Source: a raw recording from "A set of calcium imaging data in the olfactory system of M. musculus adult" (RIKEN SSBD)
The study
Two-photon GCaMP imaging at several stages of the living mouse olfactory system (sensory neuron cell bodies, their axon terminals in glomeruli, mitral/tufted cells), comparing activity during nasal airflow (natural breathing, artificial sniffing or continuous flow) and during odors at several dilutions.

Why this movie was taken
It is one trial of a series pairing valeraldehyde or benzaldehyde (1:100) with periodic or continuous airflow. Here it is valeraldehyde, periodic airflow, one artificial sniff per 0.6 s; odor, dilution and airflow are inferred from file labels (the sniff period also from the series' signals). Signal is from mitral/tufted cells, inferred to be dendrites in glomeruli; GCaMP variant not recorded. Both panels show the same 509 x 24 µm strip, 0.66 µm per pixel. Top: fluorescence, gray. Bottom: dF/F against the mean of 47-52 s: black no change, red +30%, yellow +80%, white +150% or more, blue -25%, cyan -50%; 4 µm blur, detector offset not subtracted. 207 frames, 0.106 s apart, each the mean of 3 scans, cover 47.0-68.8 s of a 76 s recording. Odor onset is not recorded; about 54 s is inferred from sampled trials. No motion or bleaching correction. The trial was not chosen for its content and may be uneventful.

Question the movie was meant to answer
Does fluorescence along the strip change with the airflow cycle or around the inferred odor time, where, and in which direction?

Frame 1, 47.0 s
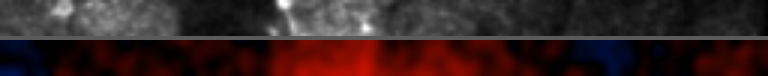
The strip crosses several glomeruli of the olfactory bulb, where sensory axons carrying the same odorant receptor release glutamate onto mitral and tufted cell dendrites. GCaMP in those dendrites reports calcium entering during synaptic excitation and spiking, while periglomerular and short-axon interneurons restrain both the axon terminals and the dendrites. The fine-textured patches are probably dendritic tufts, each patch roughly one glomerulus. The dark gap between the two brightest, about 50 µm wide, looks empty but is probably a weakly labelled glomerulus: in a paired trial with benzaldehyde it brightens by about 100%, which a vessel or unlabelled cells would not do. The few brilliant spots and the thin process beside it may be labelled somata or thick dendrites.

From other work, airflow alone drives some sensory neurons, partly through mechanosensitivity, and about half of glomeruli receive such input (PMC13116878), so glomeruli may follow each sniff before any odor arrives. The experiment asks how valeraldehyde, drawn in every 0.6 s, adds to or disrupts that rhythm.

Now, about 7 s before the inferred odor onset, the glomerulus just past the gap holds calcium about 15-20% above its own baseline average, its dimmer neighbour rises about 10%, and the rest stay near baseline, with small dips in places. Activity is therefore already uneven between glomeruli without odor. The raised one may be caught at the excited phase of a sniff, but spontaneous bursting or slow drift would look the same in one frame.

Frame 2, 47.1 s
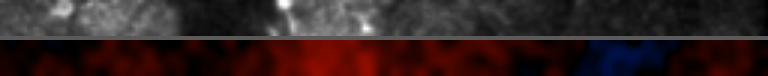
The dendrites of the glomerulus just past the gap may be starting to shed calcium, but barely. GCaMP there is still the highest on the strip relative to baseline, and it has slipped only from about 17% to 15% above baseline in a tenth of a second, a little more around the brilliant spot at its far edge. If the fall is real, synaptic drive has eased and pumps and exchangers are beginning to clear calcium while GCaMP releases it, which usually takes a few hundred milliseconds. A step this small could equally be frame-to-frame noise or the crest of a sniff response, so it cannot yet separate a rhythm from slow drift.

The neighbours barely change. The small dip at the near end has gone, while the one in the dim far region persists with a changed outline; with so little fluorescence there, noise is as likely as inhibition.

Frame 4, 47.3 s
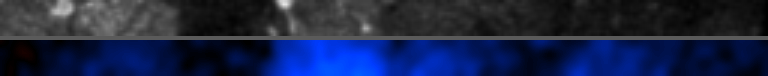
The mitral/tufted dendrites past the gap are now clearly shedding calcium: over 0.2 s their GCaMP falls from about 15% above the baseline average, through a little below it, to about 25% below. The drop is progressive and fills the glomerulus, so the decline suspected earlier is real and not noise. Excitation has probably lapsed between sniffs, leaving pumps and exchangers to clear calcium; periglomerular inhibition could steepen the fall. Because the baseline averages over the rhythm, "below" may simply mean the trough, not inhibition beneath rest.

The dimmer glomeruli beyond fall together but less, the brighter one before the gap by about 8%, and the gap hardly at all. That unevenness argues against a uniform loss of light and suggests a shared input with different strengths. A focus shift remains possible, although the bright processes stay in place. A fall lasting about 0.3 s from the first frame suits half a 0.6 s sniff, but only a rebound would show a cycle.

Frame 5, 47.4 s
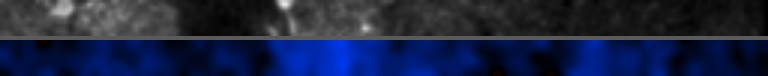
The dendrites of the glomerulus past the gap have stopped losing calcium and may be starting to regain it. GCaMP there, about 25% below the baseline average a tenth of a second ago, is now about 18% below. The far edge around the brilliant spot recovers most, to roughly 15% below, and the raw signal there brightens slightly too. Clearance has probably come into balance with renewed calcium entry, as a new volley of sensory input or release from interneuron inhibition would produce. The low point, about 0.3-0.4 s after the first frame, fits a 0.6 s sniff, but one small upward step does not yet make a rebound.

The uneven recovery may mean that some tufts are re-excited sooner, though noise could also produce it. The glomerulus before the gap does not join in: it stays about 8% below baseline, and the patch at the near end of the strip slips to about 6% below, so these may lag, or this may be noise. The dim far glomeruli stay low.

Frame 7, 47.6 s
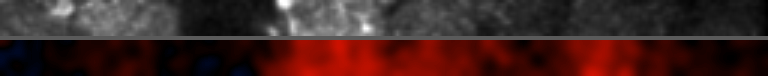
The dendrites of the glomerulus past the gap are flooding with calcium again: GCaMP jumps from about 20% below the baseline average to 15-20% above in a tenth of a second, then slows toward 25%. This is the missing rebound. It returns near the starting level about 0.6 s later, as one sniff cycle predicts, though one cycle cannot exclude spontaneous bursting. The rise is steeper than the fall, as expected if a synchronous volley from sensory axons opens glutamate receptors and calcium channels, whereas clearance is gradual.

The dim glomeruli beyond join later. The far one is still slightly below baseline when the first has already risen, then reaches roughly 20% above, so its earlier dip was probably real, not noise. Different receptor sensitivity or local inhibition could set this delay, and the staggering argues against a common brightness change. The glomerulus before the gap rises only a few percent, so it is weakly coupled to the rhythm.

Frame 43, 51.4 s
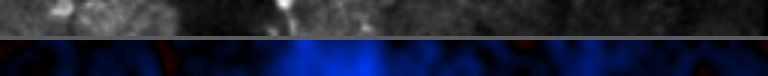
The mitral/tufted dendrites just past the gap still load and clear calcium in a rhythm nearly 4 s later, swinging from roughly 30% below the baseline average to about 25% above, much as before. Successive cycles lie 0.6 s apart, so spontaneous bursting becomes less likely than sniff-driven input, and the drive has not visibly adapted. A paired trial with continuous airflow shows almost no 0.6 s rhythm in the same glomerulus, which makes the pulsed air the likely cause. Calcium is now falling into a trough, before the inferred odor onset.

The rise remains faster than the fall, about 0.2 s against 0.3 s, as expected when a synchronous sensory volley opens channels quickly and pumps then clear the calcium.

The adjacent dim glomerulus keeps the same phase at roughly half the amplitude or less, and the one before the gap varies by several percent, slightly later. The far dim glomerulus is less regular: part of it stays near or below baseline even while the first peaks. Its earlier rise was therefore probably intermittent, not a reliable delayed sniff response; weakened input or local inhibition could explain this. Cyclic tissue motion is an unlikely source of the main rhythm, because the bright process moves by well under a micrometre.

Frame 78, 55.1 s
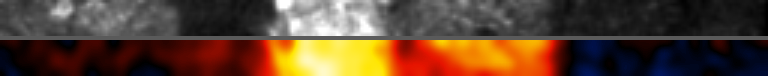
Odor has probably reached the nose: three glomeruli now load far more calcium than airflow alone produced, and in sequence. One sniff earlier, at 54.2 s, the part of the adjacent glomerulus away from the gap already peaked near 17%, against 4-10% on previous sniffs, so a first trace of odor may have arrived then. In the main burst the dendrites past the gap lead. At 54.5 s they already exceed their earlier sniff peaks of about 25%, while the adjacent glomerulus is still below baseline. By 54.6 s they reach roughly 100% and stay near there, with no trough so far, so drive probably outlasts the inhalation or overlaps slow clearance.

The glomerulus before the gap, barely moved by airflow, rises about 40-50% by 54.7 s but is nearly back by 55.0 s; the gap itself rises 15-20%. The adjacent one starts later, passes 150% in places at 54.8 s, revealing its fine dendrites, then falls to about half that. Receptor affinity could set these latencies; periglomerular inhibition or the sniff's end could shorten the responses.

The far dim region rises only slightly, then dips again. Such separate time courses with sharp borders argue against a focus shift here. Only later sniffs can show whether the pattern repeats.

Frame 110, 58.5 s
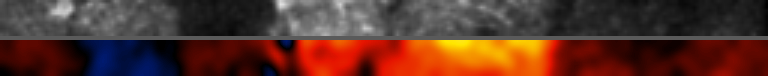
The mitral/tufted dendrites have moved into repeated, sniff-locked odor responses whose peaks shrink from sniff to sniff. The glomerulus past the gap, held near 100% at 55.1 s, now swings between roughly 10% and 65% above baseline. Its swing resembles that before odor, but its troughs no longer fall below baseline, so calcium probably does not clear fully between volleys. Receptor adaptation, transmitter depletion or growing interneuron inhibition could explain the lower peaks.

The adjacent glomerulus peaked highest on the second odor sniff, near 145% at 55.4 s, and now peaks near 80%, still with a larger swing than airflow alone gave. It rises and peaks slightly less than 0.1 s after its neighbour, so the odor-onset order persists within each sniff, probably from differing receptor affinity or local inhibition.

The glomerulus before the gap has reversed: from about 55.7 s it lies below baseline, and between the brilliant spot and the gap it now stays roughly 4-12% below through the whole cycle, suggesting sustained mild suppression. Reduced sensory input could do this as well as lateral inhibition; bleaching or slow drift remains possible. The gap does the opposite, staying about 10% raised and flaring to about 30% at 57.7 s across its full width, as a weakly labelled glomerulus would. The far end of the strip also creeps up, to about 10%. The bright processes past the gap gain less than the tufts around them, so they may belong to other, less excited cells.

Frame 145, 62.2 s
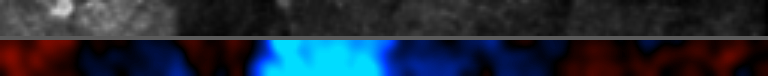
The odor response stops abruptly, and the mitral/tufted dendrites just past the gap go from strong sniff responders to nearly silent. Their last odor peak, near 60% at 60.1 s, is followed by an uninterrupted fall that crosses baseline at about 60.5 s and reaches 40% below by 61.1 s, skipping the next sniff. GCaMP then stays about 43-48% below baseline, close to the lowest value the display can show, with a swing of only a few percent. This lies well under their pre-odor troughs of about 30% below, so those troughs still contained calcium from ongoing activity. Odor has probably ended, leaving after-suppression: adapted sensory neurons, presynaptic inhibition of their terminals, periglomerular inhibition or mitral/tufted hyperpolarization could each cause it. In other work, suppressed calcium in these cells nearly always came with reduced glutamate input (PMC8059884), which favours the first two.

The adjacent glomerulus loses its odor response at the same time but keeps an airflow rhythm near its pre-odor size in the part beside its silent neighbour, from roughly 10-15% below baseline to 5-10% above. Airflow therefore probably continues, and the silence is local. Its sharp glomerular border argues against focus loss or general bleaching.

The glomerulus before the gap now varies from about 10% below to 5% above baseline, so its earlier suppression was reversible. The gap flares again at 59.2 and 61.2 s, by 20-25%, out of step with its neighbours. The far end of the strip peaks about 20% above baseline near 61 s, after the odor response, and then declines: a slow, late excitation.

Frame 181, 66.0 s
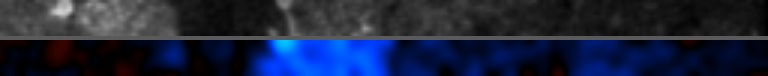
The mitral/tufted dendrites just past the gap are responding to sniffs again, but remain well below their pre-odor state. Their GCaMP stays near its floor, with sniff-timed ripples of only a few percent, until about 64.4 s. A first clear rise comes at 65.0 s, to about 36% below baseline. The next climbs from about 47% to 33% below by 65.6 s, sinks back to 46% by 65.9 s, then jumps to about 28% below. These rises start 0.5-0.6 s apart, matching the sniff period. The peaks recover while the troughs stay near their suppressed floor, so brief sensory volleys are probably getting through again while ongoing activity remains reduced. Lingering presynaptic or periglomerular inhibition, or incomplete sensory recovery, could explain this; calcium near the lower limit of what GCaMP reports would also make the troughs look fixed. The brilliant spot beside the gap lags its own glomerulus, staying lowest throughout.

The adjacent glomerulus keeps an unchanged rhythm, from roughly 15-18% below baseline to 5-12% above, so its airflow response neither grows nor fades. The glomerulus before the gap stays within about 10% of baseline, little affected by airflow, as before odor. Recovery is thus glomerulus-specific, further evidence against general bleaching.

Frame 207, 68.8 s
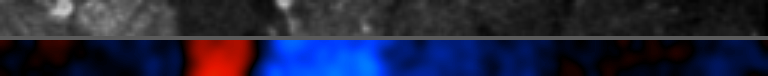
The mitral/tufted dendrites just past the gap have regained nearly their full sniff response. Their peaks climb over successive sniffs, from about 15% below baseline at 66.2 s to just above it at 68.6 s, while their troughs rise only from about 45% to 37% below, before calcium falls again to about 30% below by 68.8 s. The last full swing, about 40%, nearly matches the pre-odor one but sits lower, so phasic sensory drive has probably recovered before ongoing activity. The adjacent glomerulus follows with a smaller swing and no clear delay, as it did with airflow alone before odor, so its lag belonged to the odor response. The far dim region rises about 0.1 s later in this last cycle. A small spot there stays 20-28% above baseline from 68.1 to 68.6 s, straight through the trough of the sniff cycle, and then fades, perhaps one dendrite or soma firing independently.

At 68.8 s the gap brightens by 20-30% within one frame, filling it edge to edge while its neighbours lose calcium. This resembles its earlier flares, which supports a weakly labelled glomerulus bursting off-rhythm; a group of labelled interneurons is also possible, and where this flare goes next lies beyond the last frame.

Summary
Mitral/tufted dendrites in each glomerulus receive glutamate from sensory axons sharing one receptor type, while local interneurons restrain both, so GCaMP reports the balance of drive, inhibition and calcium clearance. From 47 to 54 s, the glomerulus past the gap loaded and cleared calcium with each 0.6 s sniff (about -30% to +25%), rising faster than it fell. Its adjacent neighbour followed more weakly and the one before the gap by several percent. At about 54.5 s, probably as odor arrived, three glomeruli were excited in sequence, to about 100%, 40-50% and 150%. The two beyond the gap then pulsed at the sniff period with declining peaks until an abrupt end near 60.5 s. From about 55.7 s the glomerulus before the gap was mildly suppressed. By 61-62 s the one past the gap was nearly silent, 43-48% below baseline, while its neighbour kept its airflow rhythm. Its sniff-locked swing returned from 65.0 s and was nearly full by 68.6 s, from a lower floor. The gap itself flared several times, and the far end of the strip rose slowly to about 20% near 61 s.

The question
Yes. Fluorescence changes both with a rhythm at the sniff period and around the inferred odor time. Airflow alone moves it both ways, mainly past the gap (47.0 s high, 47.4 s low, 51.4 s falling again). Near 54.5 s it rises strongly in three glomeruli. The sniff rhythm persists during odor in the two beyond the gap, and a deep decrease follows past the gap (62.2 s). The answer is clear for where and in which direction. A second valeraldehyde trial with periodic airflow repeats the order, the sizes and the silence. In trials with continuous airflow the pre-odor rhythm is nearly absent (amplitude about 2% against 24%), so pulsed air is its likely cause. The odor-time rhythm remains in those trials, so it may come from pulsed odor and not from airflow alone. The answer stays partial for cause: neither airflow nor odor valve was recorded, and there is no odor-free trial. Lateral tissue motion is too small to explain the main swings; a small cyclic focus change cannot be fully excluded.

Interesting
1. The glomerulus most responsive to airflow is silenced after the response ends, and its sniff peaks recover before its troughs. It also falls, to about 30% below, after valeraldehyde in continuous air, where there was little rhythm to lose, so ongoing activity itself is probably suppressed. After benzaldehyde with periodic airflow the drop is much briefer. Lingering inhibition or sensory adaptation could do this; elsewhere, suppressed calcium in these cells usually mirrors reduced glutamate input (PMC8059884). The fixed troughs may partly reflect GCaMP's lower limit. The silence is very likely real; its mechanism is unknown. Imaging sensory terminals during the same trials, with and without GABA-B blockade, would separate input loss from local inhibition.

2. The glomerulus before the gap, weakly moved by airflow, is excited briefly at onset and then falls about 5-12% below baseline, reversibly, and does so again in the second trial. Fast feedforward excitation overtaken by lateral inhibition could explain this, but so could a drop in its sensory input. I am fairly sure of the sequence. Glutamate imaging, lower dilutions and silencing short-axon cells would test the cause.

3. The gap flares by 20-30% at 57.7, 59.2, 61.2 and 68.8 s, each time across its full width and not on every sniff. It flares spontaneously in the second trial too, and rises about 100% to benzaldehyde, so it is probably a weakly labelled glomerulus with its own bursts. Confidence is moderate: the signal is near the detector offset. A structural stack and interneuron labelling would help decide whether mitral/tufted tufts or interneurons burst there.

